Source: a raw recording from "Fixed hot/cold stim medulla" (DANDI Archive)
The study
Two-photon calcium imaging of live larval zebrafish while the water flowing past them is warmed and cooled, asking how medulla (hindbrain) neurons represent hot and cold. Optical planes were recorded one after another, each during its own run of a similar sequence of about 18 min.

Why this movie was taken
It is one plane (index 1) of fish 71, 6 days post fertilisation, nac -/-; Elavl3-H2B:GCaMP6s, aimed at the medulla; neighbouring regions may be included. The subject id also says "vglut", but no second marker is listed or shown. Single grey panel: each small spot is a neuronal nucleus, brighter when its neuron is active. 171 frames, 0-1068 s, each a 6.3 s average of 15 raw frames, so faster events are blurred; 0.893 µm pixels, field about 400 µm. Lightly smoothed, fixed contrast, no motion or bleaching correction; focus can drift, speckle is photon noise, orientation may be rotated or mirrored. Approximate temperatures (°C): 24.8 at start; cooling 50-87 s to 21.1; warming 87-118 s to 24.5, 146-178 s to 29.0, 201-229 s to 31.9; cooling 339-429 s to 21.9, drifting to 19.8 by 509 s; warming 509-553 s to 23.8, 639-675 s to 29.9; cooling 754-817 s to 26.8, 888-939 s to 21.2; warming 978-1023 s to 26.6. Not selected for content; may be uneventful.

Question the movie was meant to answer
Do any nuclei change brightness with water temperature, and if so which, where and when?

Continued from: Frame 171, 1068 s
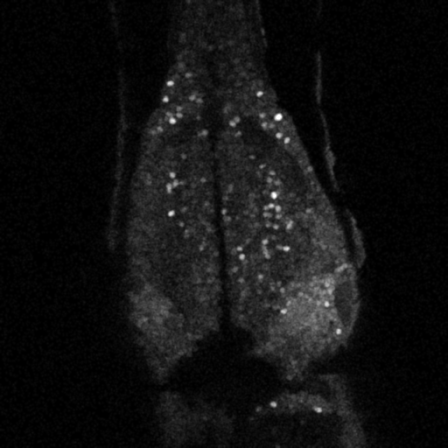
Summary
Spiking in hindbrain neurons lets in calcium, which nuclear GCaMP6s reports over seconds. In other work, sensory neurons relay skin temperature to these circuits, which bias swimming. Here most medulla neurons stayed quiet, while shoulder cells and part of a mid-medulla column remained bright through heat and cold, probably from tonic firing or strong expression. The core of the larger putative granule-cell field filled with active nuclei in all three coolings into the low 20s (about 50-101, 383-534 and 898-999 s) and emptied on each rewarming. Three rostral nuclei on the smaller-field side did the same. Other rostral nuclei, flanking the midline, were active only while hot water was cooling, at 346-396 and 785-861 s. Widespread medulla bursts peaked at 170, 333, 578 and 1030 s, with weaker ones around 641-660 s; they probably reflect swim- or arousal-linked firing, with some movement. Depth shifts recurred throughout, so some apparent gains and losses are anatomical.

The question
Yes for cold, tentatively for heat. The larger field's core brightened about 1.2-fold in the first cooling and 1.5- to 1.6-fold in the next two, with nearly the same pattern of nuclei each time. It began to fill at about 24-26 °C and lost half its activity near 22 °C on rewarming; in the long cooling it was half active by 25 °C but half lost at 21.5 °C, so level alone may not explain it. The smaller field joins weakly in the later two coolings. A matching head-ward field in another fish's recording also brightened in all three deep coolings. For heat, nuclei at the larger field's tail-ward margin and in the smaller field were active in both hot periods (about 176-258 and 666-766 s), then faded before the water cooled much. A nucleus beside the mid-medulla column was bright in both, but also at other times. Cold-preferring nuclei are far more numerous than expected if temperature is shifted in time; heat-preferring ones are not. Without motion correction and swim records, heat tuning remains unproven.

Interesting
1. The optical plane may itself follow temperature: spinal-ward nuclei are prominent in cool water and sparse in hot. Yet the larger field was diffuse at 346-371 s when they were prominent, and near its brightest at 459-471 s when they were sparse, so depth alone does not create its cold response. Moderate to high confidence; test with a calcium-insensitive nuclear marker and repeated depth stacks.

2. The bursts recruit overlapping medulla neurons on both sides, largely spare the granule-cell fields and fade within about 13 s. Similar bursts in deeper planes of this fish came near the start of cooling and near the end of the cold hold, so they do not encode heat; abrupt changes of flow or temperature might trigger them. Moderate to high confidence in real calcium, lower in its cause; test with tail tracking, then fictive swimming in paralysed fish.

3. Midline-flanking neurons fire as water cools from about 30 to 25 °C in both trials, at matching positions, but not when cooling starts near 25 °C. They might signal relief from heat. Moderate confidence in the pattern, low in its meaning; test with randomised, equal-rate cooling from several starting temperatures in tracked cells.

